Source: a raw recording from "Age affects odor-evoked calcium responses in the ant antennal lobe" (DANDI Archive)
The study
The authors image calcium in the antennal lobe of living clonal raider ants (Ooceraea biroi) given general odorants, alarm pheromones or paraffin oil solvent, to ask whether odour coding differs between young, nurse-like ants (about two weeks) and older, forager-like ants (about two months).

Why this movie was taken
It is one of many recordings across ants, ages, odours and two concentrations (3% or 48%), not chosen for what it shows. A 20-day-old worker is given 48% 4-methyl-3-heptanone, an alarm pheromone, triggered from 2.4 to 7.4 s. GCaMP6s in Orco-positive olfactory sensory neurons reports calcium in their axons in the glomeruli. Two-photon, right antennal lobe; up is lateral, right is anterior. Top row: mean of 4 planes 25-70 µm deep; bottom row: mean of 4 planes 85-130 µm deep. Left: fluorescence, with separate contrast for each row. Right: dF/F against the first 3 volumes (dark grey no change, brighter a rise, black a fall). 40 volumes, 1.21 s apart, 0 to 47.18 s; 0.385 µm per pixel. Only 8 of 33 planes are used, so other glomeruli are missed. Planes are aligned in x and y only: depth shifts can cause flicker or bright and dark mottling, and bleaching slow dimming; neither is corrected.

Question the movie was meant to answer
Does fluorescence in the antennal lobe change around the odour stimulus, and if so where, when and in which direction, and can this be told apart from motion or bleaching?

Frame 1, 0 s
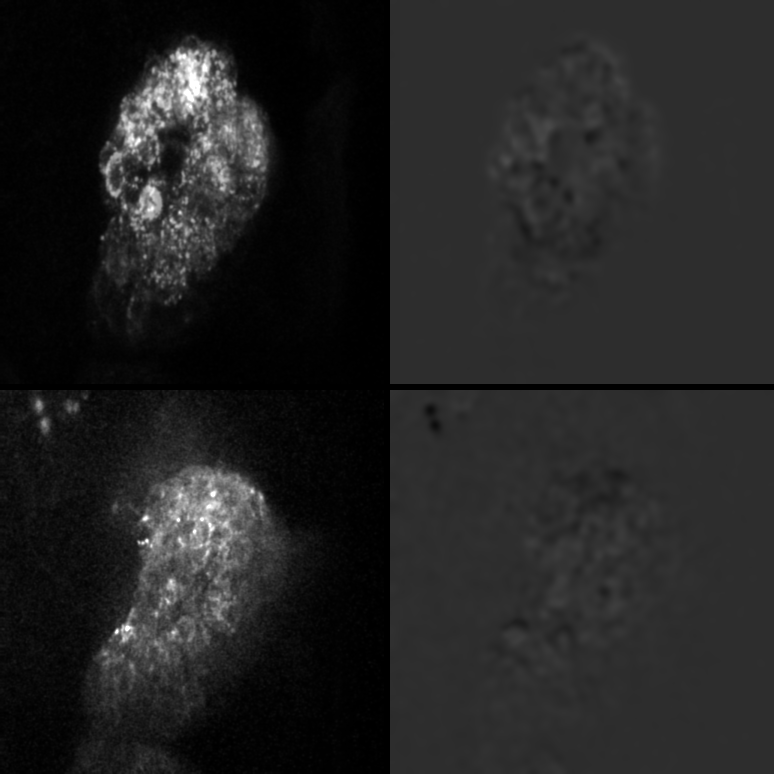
The antennal lobe is at rest, with the alarm pheromone still 2.4 s away. Olfactory sensory neurons in the antenna send their axons here, and in insects generally, neurons sharing an odorant receptor converge on the same glomerulus, where they contact projection neurons and local interneurons. Orco, the co-receptor, forms an odour-gated cation channel with each tuning receptor. Odour depolarises the antennal neuron, spikes reach the lobe, and calcium entering the terminals should brighten GCaMP6s. Clonal raider ants have roughly 500 glomeruli, and earlier work found that alarm pheromones activate only a few of them, so this trial asks which, if any, respond in a 20-day-old worker.

Labelled axons fill the superficial neuropil with bright puncta, and some outline rounded glomeruli, including a strongly fluorescent one on the posterior side. Resting brightness reflects sensor amount as well as calcium, so that glomerulus need not be active. The dark central gap lacks labelled terminals and probably holds other neurons' processes or tracts. Deeper glomeruli are less distinct.

No glomerulus stands out in dF/F. This volume is part of its own baseline, so the faint paired light and dark mottling mostly gives the level of noise and movement that a real response must exceed.

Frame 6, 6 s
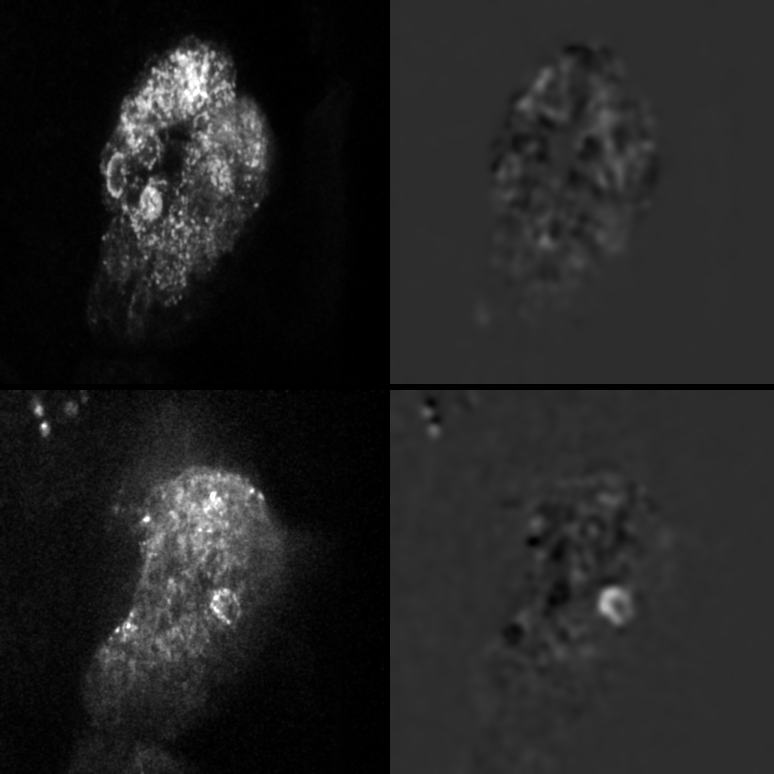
The alarm pheromone has probably recruited the sensory neurons of one glomerulus, in the deeper anterior part of the lobe, and perhaps a second group. Nothing stands out as odour is triggered at 2.4 s; in the deeper glomerulus a faint arc appears at about 4 s, a clear ring by 5 s, and it is brighter still at 6 s. Odour travel to the antenna and GCaMP6s's slow rise could explain the lag.

The rise is strongest around the rim and weaker in the core. In many ants and bees, sensory axons end mainly in the outer glomerular layer, leaving the core to other neurites, so the ring fits calcium entering their terminals.

A small, dim cluster of labelled puncta at the superficial posteromedial edge also starts brightening at 5 s and has more than doubled by 6 s. Its onset matches the ring's, so I count it as a candidate second response, although it has no glomerular outline yet.

The tissue has probably also shifted in depth: paired light and dark mottling has grown at both depths, and spots outside the lobe flicker too. One coherent ring that keeps strengthening fits a response better; decay after odour ends would support this. The superficial anterior brightening is too patchy to call.

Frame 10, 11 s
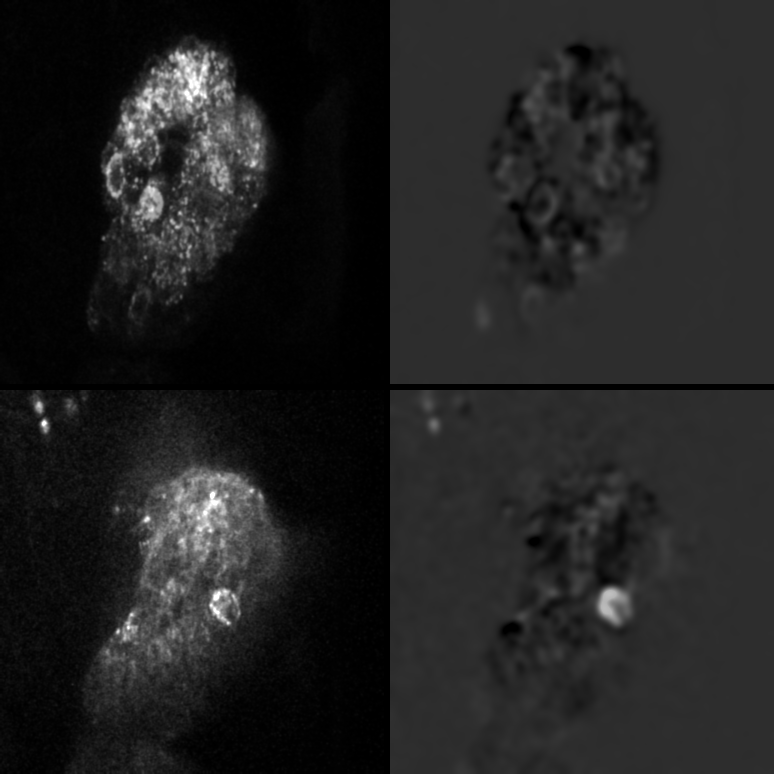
The sensory neurons of the deeper anterior glomerulus keep their terminals loaded with calcium after the odour trigger ends at 7.4 s. Its signal rises further from 6 to about 8 s, then holds to 11 s. The rim gains roughly three quarters over its starting fluorescence and the core about a third, so in fluorescence it remains a bright shell around a dimmer centre; the fuller disc in dF/F comes partly from smoothing.

The decay predicted earlier has not begun. Alarm pheromone lingering in the air or on the antenna, continued firing and GCaMP6s's slow decay could all prolong the signal. A lasting depth shift could too, but the spots outside the lobe change between 10 and 11 s while this glomerulus barely does. A second trial of the same odour in this ant brightened the same glomerulus, whereas an ethylpyrazine trial moved the lobe strongly without doing so. Both favour a response.

The superficial posteromedial puncta also climb, to almost four times their starting fluorescence by 8-10 s, and did so more weakly in the repeat, making a second response likelier.

Superficially, the strongly labelled posterior glomerulus gains only a thin bright rim with dark edges, as a displaced structure would. Dark patches nearby probably reflect movement, perhaps with bleaching, so they are weak evidence for inhibition.

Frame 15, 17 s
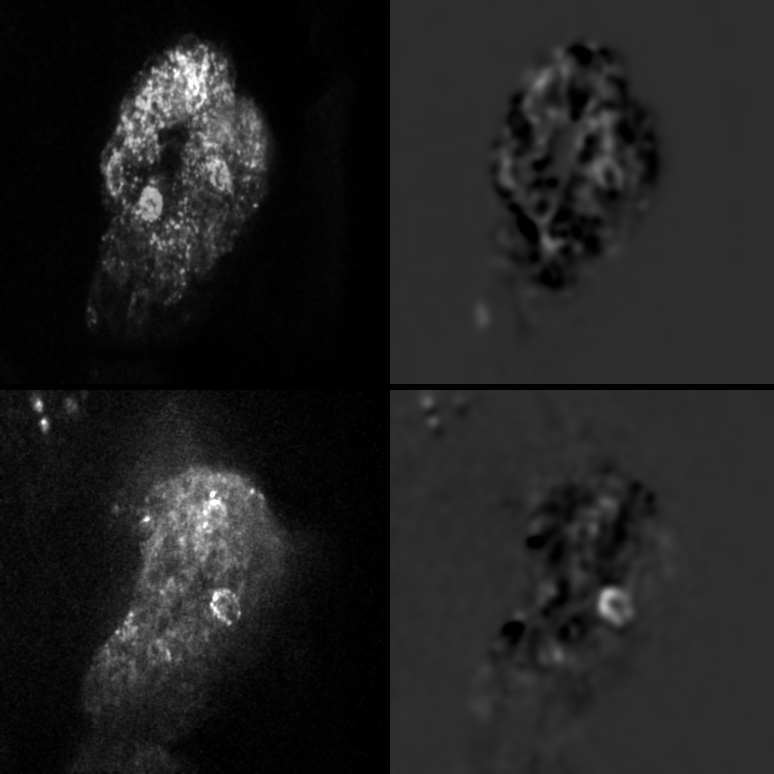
The sensory neurons of the deeper anterior glomerulus probably still hold raised calcium in their terminals about 10 s after the odour trigger ended, though the signal is weakening. Its dF/F stays nearly solid to about 13 s, then the core darkens and a dimmer ring remains by 17 s. Calcium clearance and GCaMP6s unbinding could begin the decay predicted earlier, with the densely innervated rim staying visible longest. The superficial posteromedial puncta behave differently: they step up again at about 15 s, to nearly five times their starting fluorescence, and hold to 17 s.

The lobe also seems to shift in depth between 13 and 15 s, so part of the deeper hollowing, and of that late step, may come from sampling a different slice. Superficially, light and dark mottling strengthens abruptly and stays. The rounded glomerulus on the posterior edge loses its clear outline, a faint medial one nearly disappears, and an anterior one becomes more distinct. Gains beside losses at both depths fit displacement better than new excitation or inhibition, so I would not count the superficial anterior ring, or a small bright patch deeper and medially, as responses.

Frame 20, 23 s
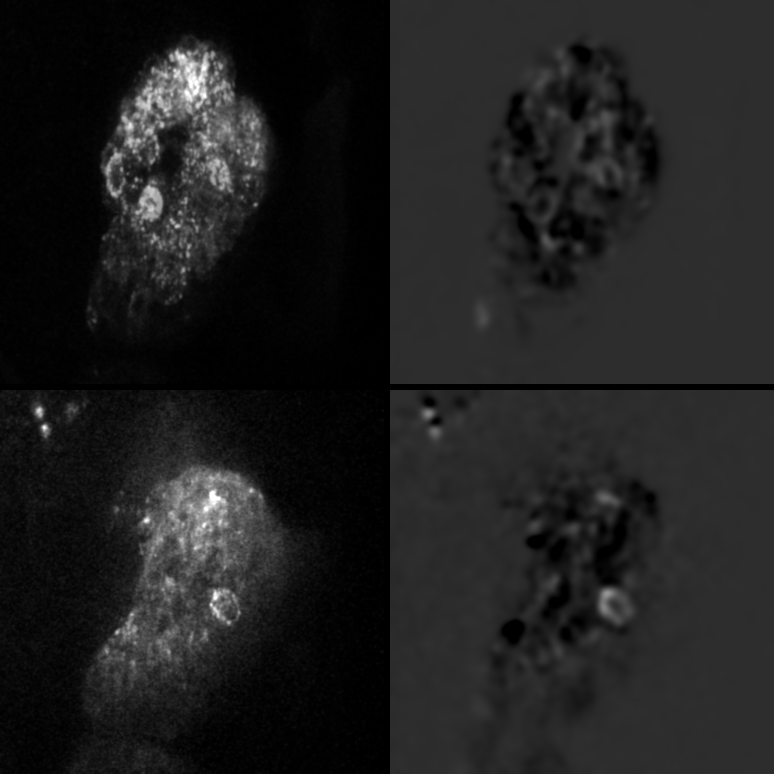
The sensory neurons of the deeper anterior glomerulus are probably still clearing calcium from their terminals. The ring's dF/F fades slowly from 17 to 23 s but remains the most coherent gain in the lobe, with its core staying dimmer than its rim. About 16 s after the odour trigger ended, GCaMP6s unbinding alone, usually a matter of seconds, is unlikely to explain so long a tail. In Camponotus ants, calcium in projection neurons, the next cells in the pathway, mostly returned to baseline within several seconds of odour offset (PMC2841603). Residual pheromone, continued firing or slow calcium extrusion are likelier, though the movie cannot tell which. The superficial posteromedial puncta have also begun to dim, but are still about four times brighter than before odour.

The superficial lobe seems to move partly back toward its earlier depth at 22-23 s: the rounded glomerulus on the posterior edge regains its outline, and much of the mottling weakens. That reversal supports displacement as the cause there. The deeper ring neither vanishes nor refills with it, so its decline looks more like decay than resampling, although deeper dark patches persist and the spots outside the lobe still shift.

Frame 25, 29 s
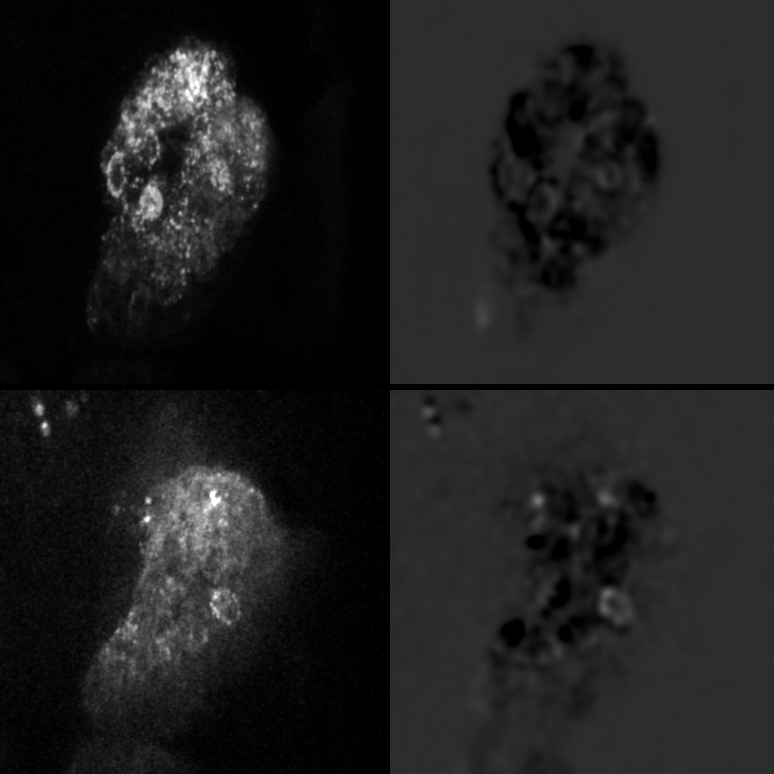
The sensory neurons of the deeper anterior glomerulus probably continue returning toward rest, but slowly. Their terminals still form the clearest ring in dF/F at 29 s, about 22 s after the odour trigger ended, though the rim is dimmer and more broken than at 23 s. A gradual decline in the same glomerulus fits falling calcium, with bleaching perhaps adding to it; the incomplete recovery keeps residual pheromone, continued firing and slow calcium removal all possible.

The superficial posteromedial puncta, which began brightening during the odour, stay about three and a half times their starting fluorescence. No glomerulus shows a convincing new, late response. Superficially, the partial rings fluctuate between volumes and the anterior one has weakened by 29 s, while dark patches dominate, as expected from displacement with some bleaching. In the deeper lobe, a compact spot at the posterolateral edge brightens from about 24 to 27 s and then holds, matching a labelled punctum that becomes sharper there. It lacks a glomerular outline and starts long after the odour, so a bright structure moving into these planes is likelier than activity.

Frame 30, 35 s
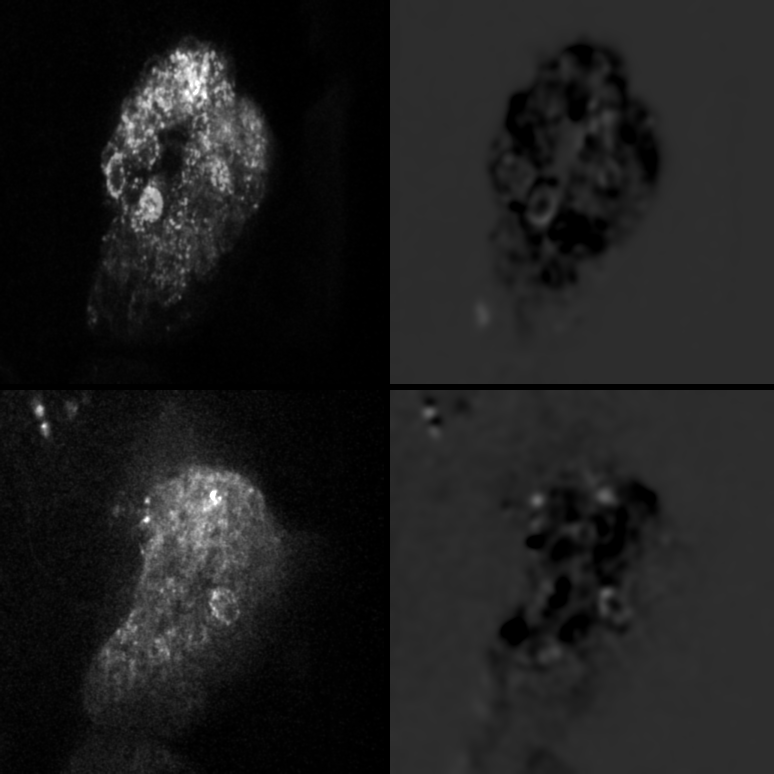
The sensory neurons of the deeper anterior glomerulus probably have only a little extra calcium left in their terminals, about 28 s after the odour trigger ended. The glomerulus still shows a nearly complete ring in dF/F at 30-31 s, but this thins from 33 s and by 35 s is a broken rim, brightest on its posterolateral side. Its labelled outline is still present in the fluorescence, so it has not simply left these planes. Falling calcium remains the likeliest cause, though bleaching and a small tilt or depth shift could make the loss uneven. The superficial posteromedial puncta remain nearly four times brighter than before odour, with no clear decay in this interval, so an offset in depth may be helping to hold their signal up.

The strongly labelled superficial glomerulus on the posterior side does not show a convincing delayed response. Its rim brightens at 30 s, is almost lost at 34 s and returns within one volume at 35 s, while dark patches beside it deepen. Spontaneous firing cannot be excluded, but repeated gains beside losses fit displacement better. The deeper posterolateral spot stays about as bright, without a glomerular shape.

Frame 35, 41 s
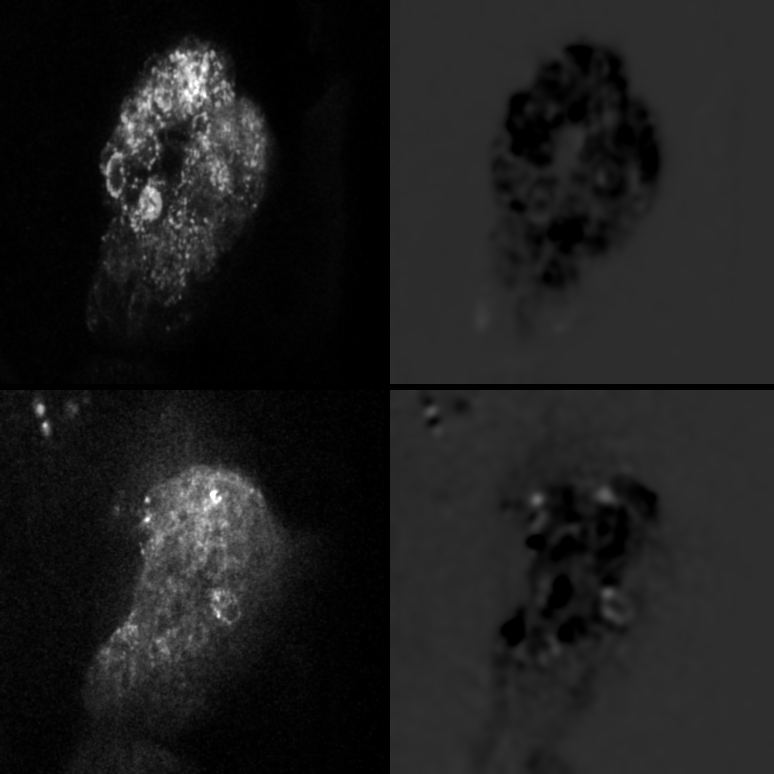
The sensory neurons of the deeper anterior glomerulus are probably close to rest, about 34 s after the odour trigger ended. Their ring in dF/F is visible at 36 s, faint at 38-40 s, and dim but more continuous again at 41 s. Averaged over the glomerulus, fluorescence has returned to about its starting level, and only the dimming of the rest of the deeper lobe, by about 17%, leaves it looking raised. The brief return at 41 s was probably a matter of which slice was sampled, not new calcium entry. A lasting depth offset could also keep the outline visible, so this weak remainder is less secure evidence of activity than the early rise.

The superficial posteromedial puncta now dim clearly, from nearly four times their starting fluorescence at 35 s to a little over twice by 40-41 s, as a slowly ending response or a changing depth would both produce.

No other glomerulus shows a convincing late response. The strongly labelled superficial posterior glomerulus loses its bright rim between 36 and 38 s, and only a dim outline comes and goes afterwards. Dark patches widen across the posterolateral superficial lobe, which fits displacement plus bleaching better than delayed inhibition, although the movie cannot exclude some inhibition.

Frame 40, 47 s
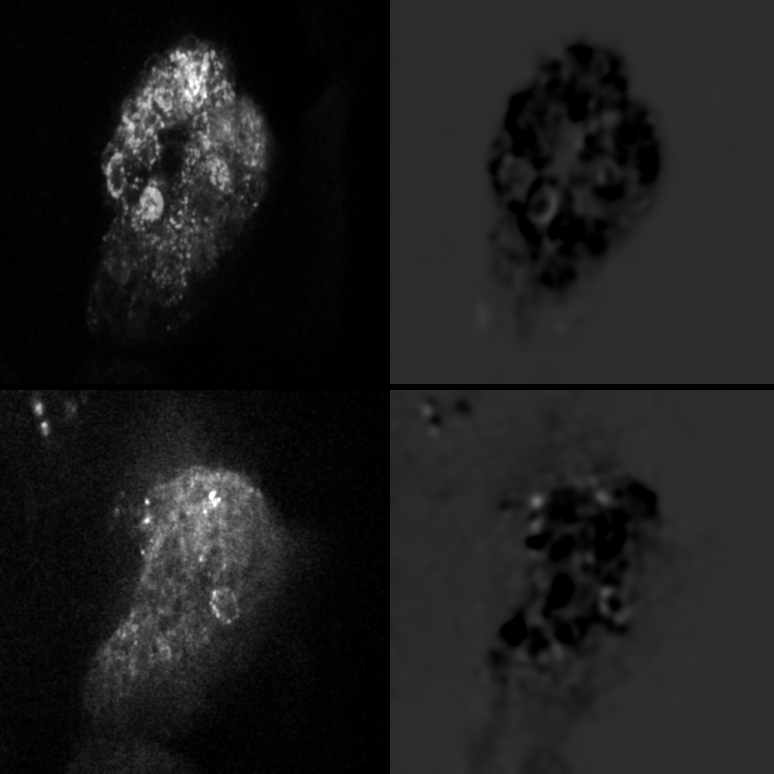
The sensory neurons of the deeper anterior glomerulus are probably near rest about 40 s after the odour trigger ended. Their dF/F ring is still dim but fairly complete at 42-44 s, then breaks up from 45 s, leaving a patchy rim around a dark core. The core of the labelled outline drops below its starting fluorescence while the rim holds, so a different slice probably contributes, and I would not read this as a last step of calcium clearance. The superficial posteromedial puncta are still about twice as bright as before odour.

The strongly labelled superficial posterior glomerulus regains a bright rim at 46 s, with a dark crescent beside it, while mottling sharpens at both depths. It did this at 30 and 35 s too, which fits recurring displacement better than a late response, though spontaneous firing remains possible.

Overall, one glomerulus in these planes convincingly brightened soon after odour onset and slowly faded, and a posteromedial cluster probably did too. Both recurred in another trial of this odour in the same ant and neither responded that way to ethylpyrazine. That fits sparse alarm-pheromone coding, but unsampled glomeruli could have responded. The widespread dimming cannot be separated from movement and bleaching, and this ant alone, without solvent or other ages, cannot address ageing.

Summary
Antennal olfactory sensory neurons send odour-evoked spikes to their glomeruli, where calcium entering the axon terminals brightens GCaMP6s. Before the 48% 4-methyl-3-heptanone, no glomerulus in these planes stood out. After the trigger opened at 2.4 s, the terminals of one deeper anterior glomerulus gained signal: a faint arc at about 4 s, a ring by 5 s and a plateau from 8 s, with the rim up by about three quarters and the core by about a third. The rise outlasted the trigger's end at 7.4 s, staying high to about 13 s. The core then darkened, leaving a ring that faded to near its starting level by 35 s and was patchy by 47 s. A small cluster of puncta at the superficial posteromedial edge also brightened from 5 s, reached nearly five times its starting fluorescence at about 15 s and was still twice as bright at 47 s; it is a probable second response. Lingering pheromone, continued firing or slow calcium removal could explain the tails. Light and dark mottling and spreading dark patches developed across both depths, probably from tissue displacement plus bleaching. Restricted recruitment fits sparse alarm-pheromone coding known from earlier work, but most planes were not sampled.

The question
Largely yes for brightening, no for dimming. Fluorescence rises in one deeper anterior glomerulus, starting at about 4 s, strongest from 8 to 13 s and slowly declining; compare 0, 11, 23 and 35 s. Its timing, coherent shape and gradual fade favour a sensory response, and bleaching cannot brighten it. In a second trial of the same odour in this ant the same glomerulus and the same posteromedial puncta brightened, while ethylpyrazine, despite a strong lobe movement, gave no ring and no lasting gain in the puncta. Depth movement still probably adds to the signal: the surrounding labelled texture drifts from its starting pattern during the same volumes, and the outline, indistinct at 0 s, remains at 47 s with little dF/F excess. The puncta are less secure, because they step up with the shift at 13-15 s and do not fully recover. The superficial posterior rim (11, 35 and 47 s) flickers beside dark edges, fitting displacement. Both depths lose about a fifth of their fluorescence by 47 s, which cannot be separated into bleaching, movement or inhibition.

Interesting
1. The terminals kept raised calcium for roughly 20 s or more after the trigger ended, longer than the several seconds typical of projection neurons in Camponotus ants (PMC2841603). This could prolong the alarm signal. I am fairly sure of a slow tail, which recurred in the second trial, but not of its source. Measuring odour at the antenna, recording sensory spikes and imaging projection neurons would separate lingering odour, firing and slow clearance.

2. The responding glomerulus lost signal in its core before its rim. Inner and outer terminals might differ in density or calcium handling, but a depth shift at 13-15 s makes this uncertain. Fast volumetric imaging with a calcium-independent reference label, then axon and synapse staining, would test it.

3. The strongly labelled superficial posterior glomerulus showed no convincing response, while dim posteromedial puncta brightened several-fold. Resting brightness therefore did not predict responsiveness; it could reflect more axons, more sensor or higher resting calcium. I am confident of the contrast, but its cause is a guess. A reference fluorophore, an odour panel and temporary removal of antennal input would help distinguish these.

